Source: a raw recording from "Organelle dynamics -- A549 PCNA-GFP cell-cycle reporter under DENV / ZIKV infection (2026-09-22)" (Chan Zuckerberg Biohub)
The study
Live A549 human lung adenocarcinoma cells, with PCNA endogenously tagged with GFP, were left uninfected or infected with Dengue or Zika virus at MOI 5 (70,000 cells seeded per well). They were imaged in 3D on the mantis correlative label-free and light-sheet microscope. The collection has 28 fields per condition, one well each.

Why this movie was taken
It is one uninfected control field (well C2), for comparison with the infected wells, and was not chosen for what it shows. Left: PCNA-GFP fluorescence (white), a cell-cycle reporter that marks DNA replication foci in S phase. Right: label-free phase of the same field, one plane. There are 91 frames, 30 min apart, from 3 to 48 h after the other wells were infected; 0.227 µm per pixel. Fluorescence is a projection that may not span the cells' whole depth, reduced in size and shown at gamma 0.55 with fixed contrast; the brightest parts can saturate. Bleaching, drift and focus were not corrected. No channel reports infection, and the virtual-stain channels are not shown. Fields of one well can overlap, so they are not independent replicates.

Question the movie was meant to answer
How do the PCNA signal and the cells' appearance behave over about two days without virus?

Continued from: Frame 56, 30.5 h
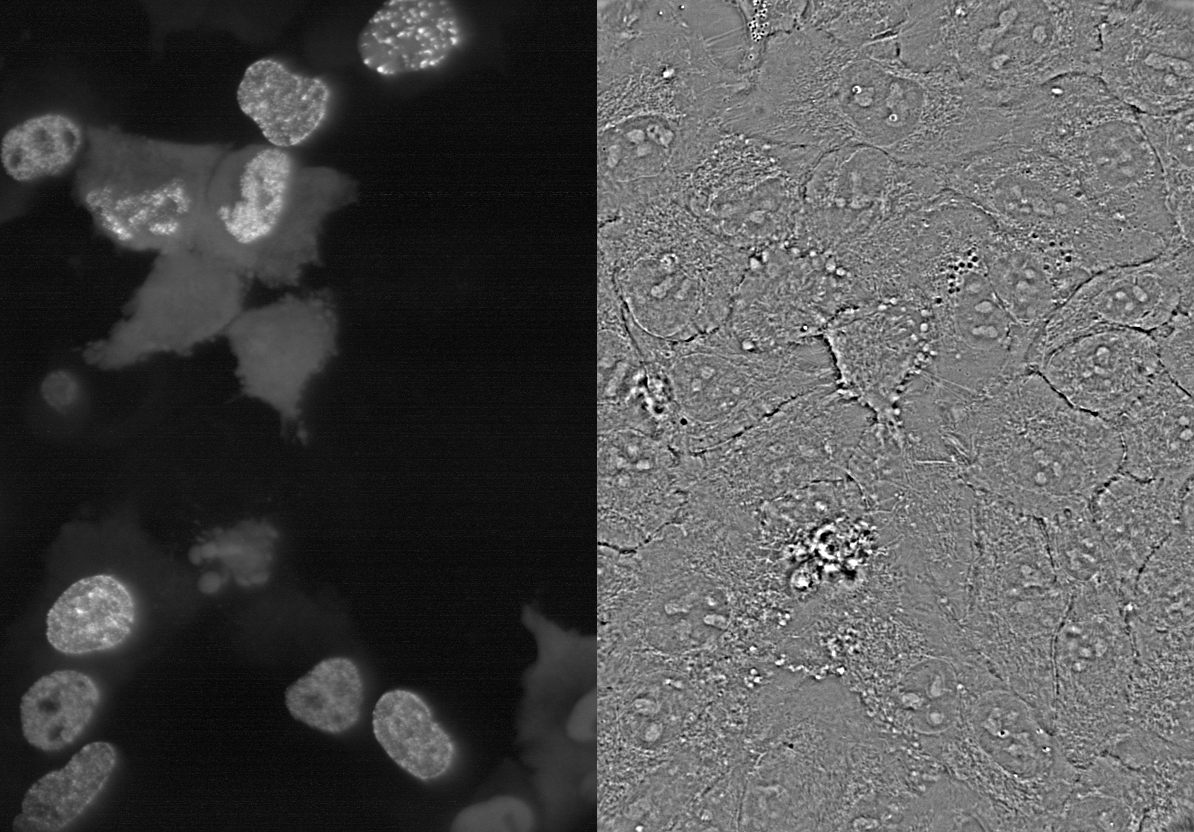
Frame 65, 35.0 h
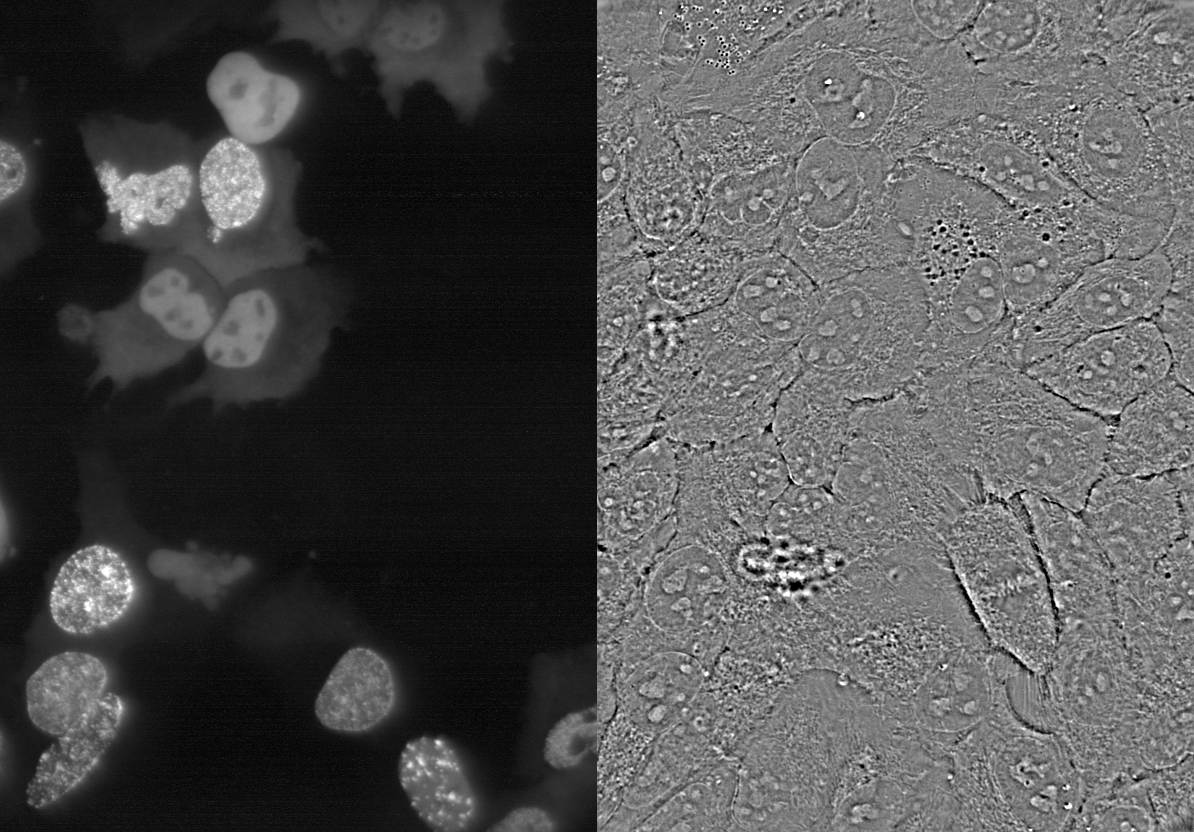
The topmost nucleus completes late S, G2 and mitosis. Its coarse foci are gone by 31.0 h, ending a 15 h S phase; PCNA fills the cell by 33.5 h, and by 34.0 h there are two respreading daughters with faint nuclei in PCNA-rich cytoplasm, so G2 again lasts about two hours. The nucleus below follows: its foci coarsen by 33.0 h, only a few persist at 34.0 h, and the nucleus is smooth by 34.5 h as the last clamps unload.

The upper edge daughters keep dense foci for at least 4.5 h, which favours S phase over transient repair. In the lobed one, PCNA between foci rises above cytoplasm, weakening the leaky-nucleus suggestion, although its shape and the other's small bleb still suggest faulty nuclear assembly. The daughters below show nucleoli by 31.0 h, then accumulate PCNA slowly.

The slower sister from the 10.0 h division becomes granular by 31.0 h at the bottom border, about 11 h after its twin, so sisters can leave G1 very differently. The faster twin now reaches late-S foci while its neighbour stays finely granular. Untagged cells also cycle: at 35.0 h one shows a central chromosome band, probably a metaphase plate, despite incomplete rounding.

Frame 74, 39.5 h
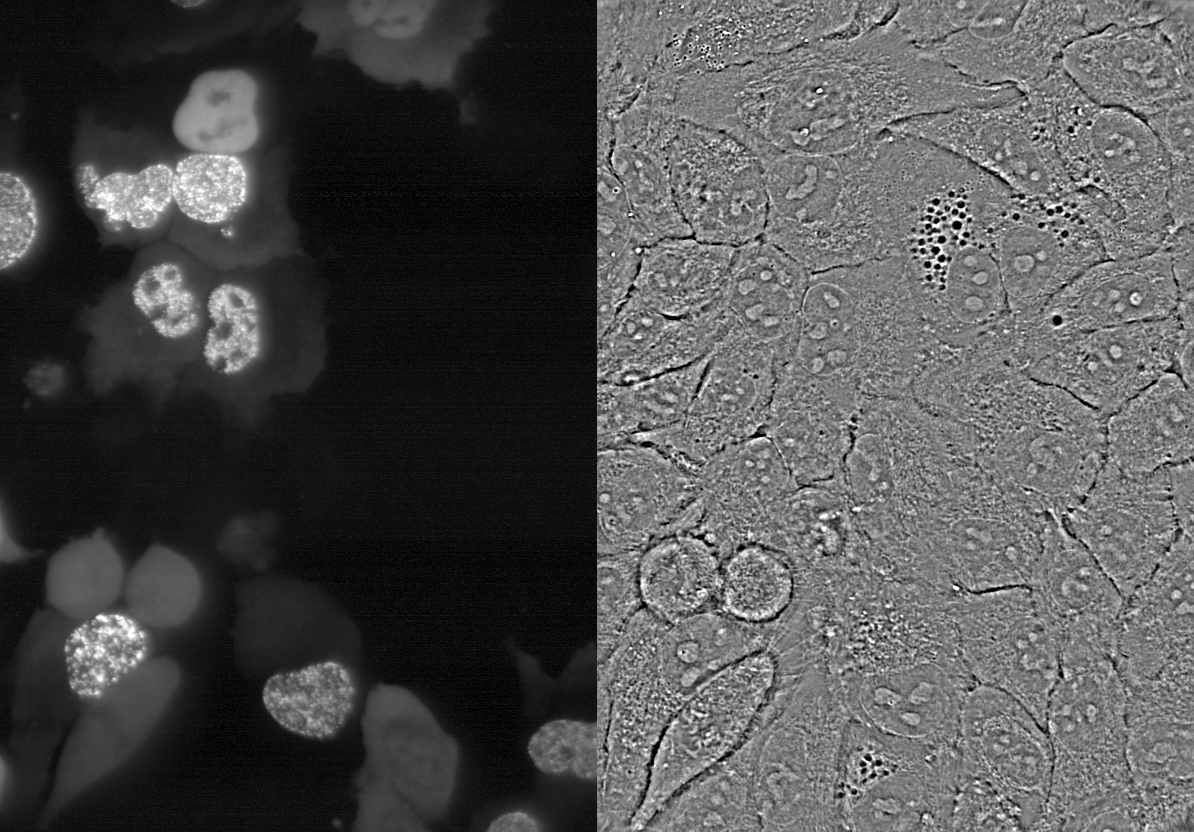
Three lower cells pass from late S into division after short G2s. The left cell's foci coarsen by 36.0 h and leave only a few rim spots at 37.0 h; it is a PCNA-filled sphere by 39.0 h, with a faint line that is probably the metaphase plate, and two round daughters by 39.5 h. The elongated cell below is smooth by 37.0 h and has cell-wide PCNA by 39.5 h while still flat, so its envelope has probably just failed. The lower-right cell is smooth by 35.5 h after about 15.5 h of S phase, fills with PCNA by 38.0 h, is cleaving at 38.5 h, and shows a faint re-formed nucleus at 39.5 h.

G2 is not always short: the upper smooth nucleus is unchanged after 5 h. The daughters born near 30.5 h start S half an hour apart, by 38.0 and 38.5 h, after about 7.5–8 h of G1.

The central dead remnant loses refractility and shrinks, consistent with lysis or clearance. Perinuclear droplets multiply and cluster in an untagged cell and begin to fill its neighbour, without virus. They are darker than the cytoplasm while dense nucleoli are brighter, so fluid-filled vacuoles are as plausible as lipid.

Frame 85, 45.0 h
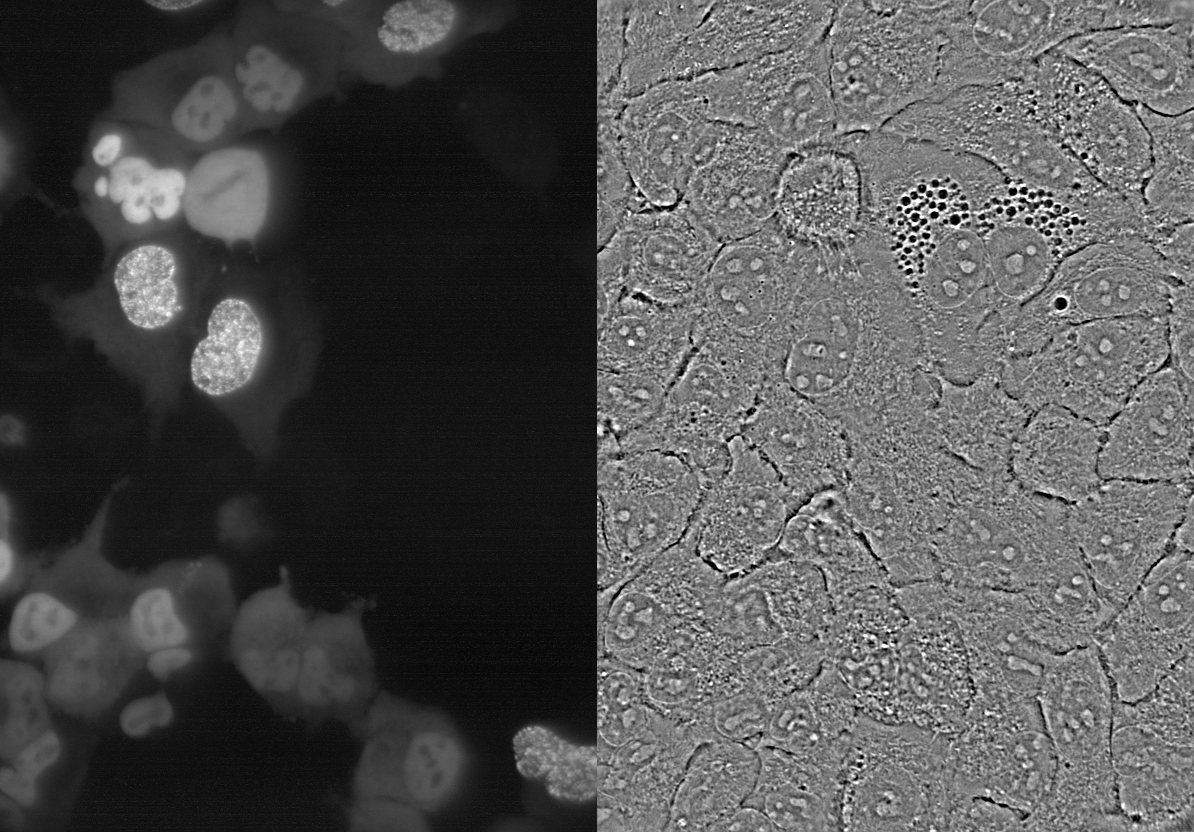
The two oddly assembled sister nuclei complete S phase, so their defects did not stop replication. Their foci coarsen from about 41.0 h. The rounder nucleus is smooth by 43.5 h and by 45.0 h has become a mitotic sphere on retraction fibres, with a dark bar in its PCNA where a metaphase plate excludes it. S phase lasted about 14 h in both and G2 about 1.5 h in the rounder one. The lobed sister unloads its last clamps by 44.5 h. Its larger satellite body, probably a micronucleus, carries foci and brightens smoothly by 44.0 h, within half an hour of the main nucleus, so it imported PCNA and probably replicated in step.

The flat elongated cell divides by 40.0 h, and abnormally: one daughter's chromatin forms two small separate nuclear bodies that persist, the other's a lobed nucleus, suggesting missegregation, perhaps because the mother never fully rounded. The smooth upper nucleus divides between 40.5 and 41.5 h after a G2 of about 6.5 h, so it was delayed, not arrested. Two lower cells lose their foci by 41.0 h, fill with PCNA by 43.0 h and divide by 43.5 h. One top daughter shows foci by 42.0 h and its sister by 43.0 h, after eight to nine hours of G1, while the middle pair keeps replicating.

Dark droplets keep multiplying beside two adjacent untagged nuclei; lipid in other label-free phase work has a high refractive index [PMC6027917], so their dark contrast leaves lipid unproven.

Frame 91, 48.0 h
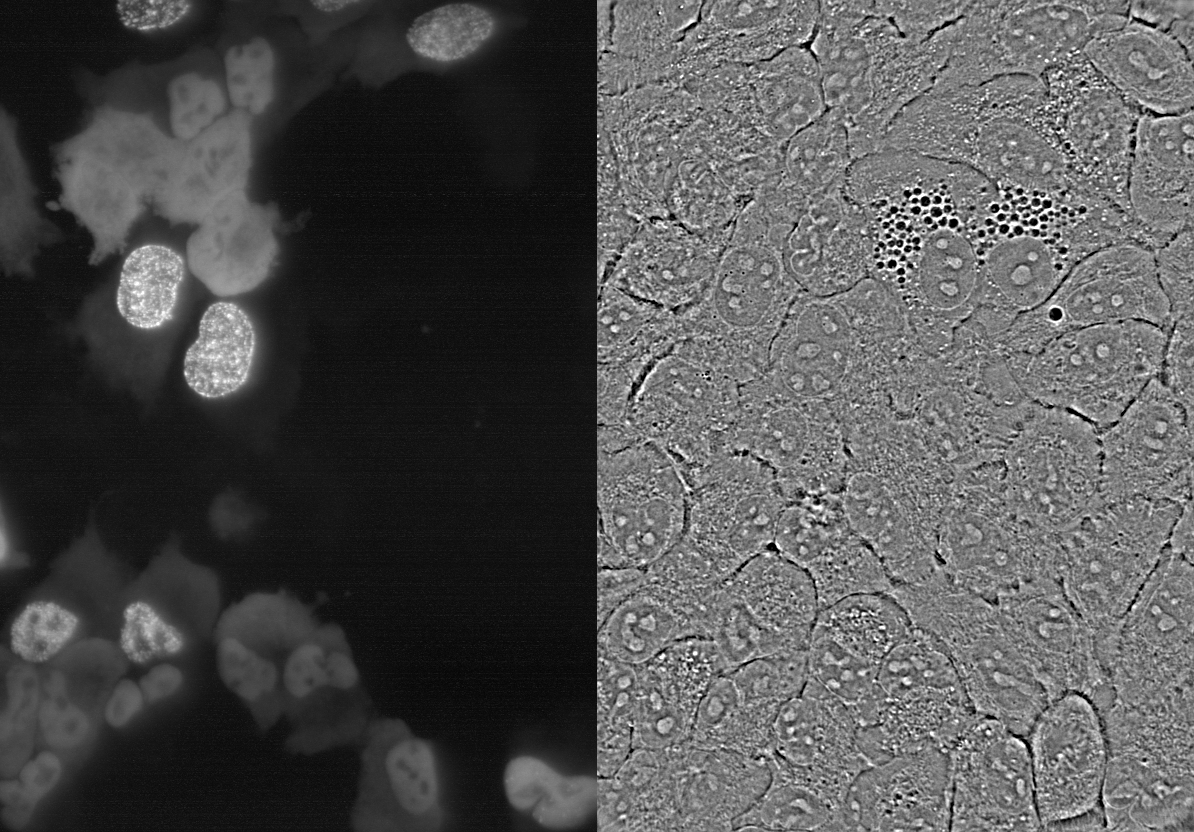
Both abnormal sister nuclei have now divided, so the uninfected cells tolerate these defects without arresting. The rounder sister splits by 45.5 h, with blebbing daughters. The lobed one is a PCNA-filled sphere at 46.0 h and two cells by 46.5 h, its G2 only about 1.5 h. Its satellite bodies disappear into that sphere, so their envelopes probably failed with the main one; whether their chromosomes rejoined the daughters cannot be seen. In all four daughters PCNA stays largely cytoplasmic 1.5–2.5 h later: where nuclei can be made out they are about as bright as the cytoplasm, whereas their mothers reached about 1.5 times at that age and most other daughters two to four times. Both mothers' mitotic spheres were also among the most PCNA-rich in the field, so excess PCNA is as plausible as an inherited import or envelope defect.

Two lower-left nuclei start S at 46.0 and about 47.5 h; if born near 39.5 h, their G1 lasted roughly 6.5–8 h. The lower-right edge nucleus unloads its coarse foci between 47.5 and 48.0 h. The middle pair still replicates after 9.5–10 h. An untagged cell rounds up with a probable metaphase plate at 46.0 h, so cycling continues in the crowded layer.

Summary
PCNA is the sliding clamp of the replication fork, and here it reports each cell's cycle stage. It is diffuse around dark nucleoli in G1 and G2, focal in S phase, and cell-wide once the nuclear envelope fails. The tagged A549 cells began asynchronously (3.0 h) and kept cycling to 48 h. Fine foci gave way to rim-lining foci, then a few large late-S spots that dispersed as clamps unloaded. S phases followed from start to finish lasted about 13 to 19 h, and G2 was usually 1.5 to 3.5 h, with one near 6.5 h. G1 was often 6.5 to 8.5 h but far more variable: sisters born at 10.0 h entered S phase at 20.0 and 31.0 h. Untagged cells also divided, with a probable metaphase plate at 35.0 h. Cells crawled, divided and spread until the island's gaps had closed into a crowded layer (28.0 to 48.0 h). One cell stretched across two bodies (14.5 h) blebbed at both ends as its tether beaded at 23.0 h, probably by apoptosis, and its remnants later lost refractility.

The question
Partly. Without virus, PCNA repeatedly passes from smooth to focal to smooth to cell-wide and back into daughter nuclei, with no sign of general arrest. The cell below the upper edge shows it best: foci from 11.0 to 27.5 h, mitosis at 30.0 h, daughters in S phase by 38.0 and 38.5 h. Phase shows crowding, mitotic rounding, one clear death and droplet accumulation (28.0 to 48.0 h), so none of these needs infection; misshapen nuclei and a division leaving small extra nuclear bodies (40.0 h) do not either. One field with few tagged cells cannot give rates, and cells crossing the borders were lost. Brightness over time is unreliable because bleaching was not corrected. Any effect of virus needs the infected wells.

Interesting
1. The upper edge cell's daughters (born 16.5 h) kept much PCNA cytoplasmic, had lobed nuclei and entered S phase late, after 12.5 to 14 h; at 48.0 h their own daughters' nuclei, where visible, were about as bright as cytoplasm, against two to four times in most other daughters of that age. This lineage's mitotic cells were also among the richest in PCNA. Excess PCNA or an inherited envelope or import defect could explain it. The pattern is clear, the cause uncertain. Test with lamin staining, an NLS reporter and PCNA quantification across lineages.

2. A satellite body beside the lobed nucleus carried foci and lost them within half an hour of it (44.0 to 44.5 h). Probable micronuclei may therefore replicate on time, whereas those in other systems often lag [PMC8080619]. Moderate confidence; test with EdU, DNA and lamin B1 labelling in 3D.

3. Two adjacent untagged cells, probably sisters from a division at 23.0 to 23.5 h, filled with droplets between 28.0 and 48.0 h; similar droplets appear in two other uninfected fields of this well. They are dark where nucleoli are bright, so vacuoles are as likely as lipid stores, unless focus inverts the contrast. Accumulation is certain, identity is not. Test with BODIPY and lysosomal dyes; this matters because flaviviruses can alter lipid droplets.

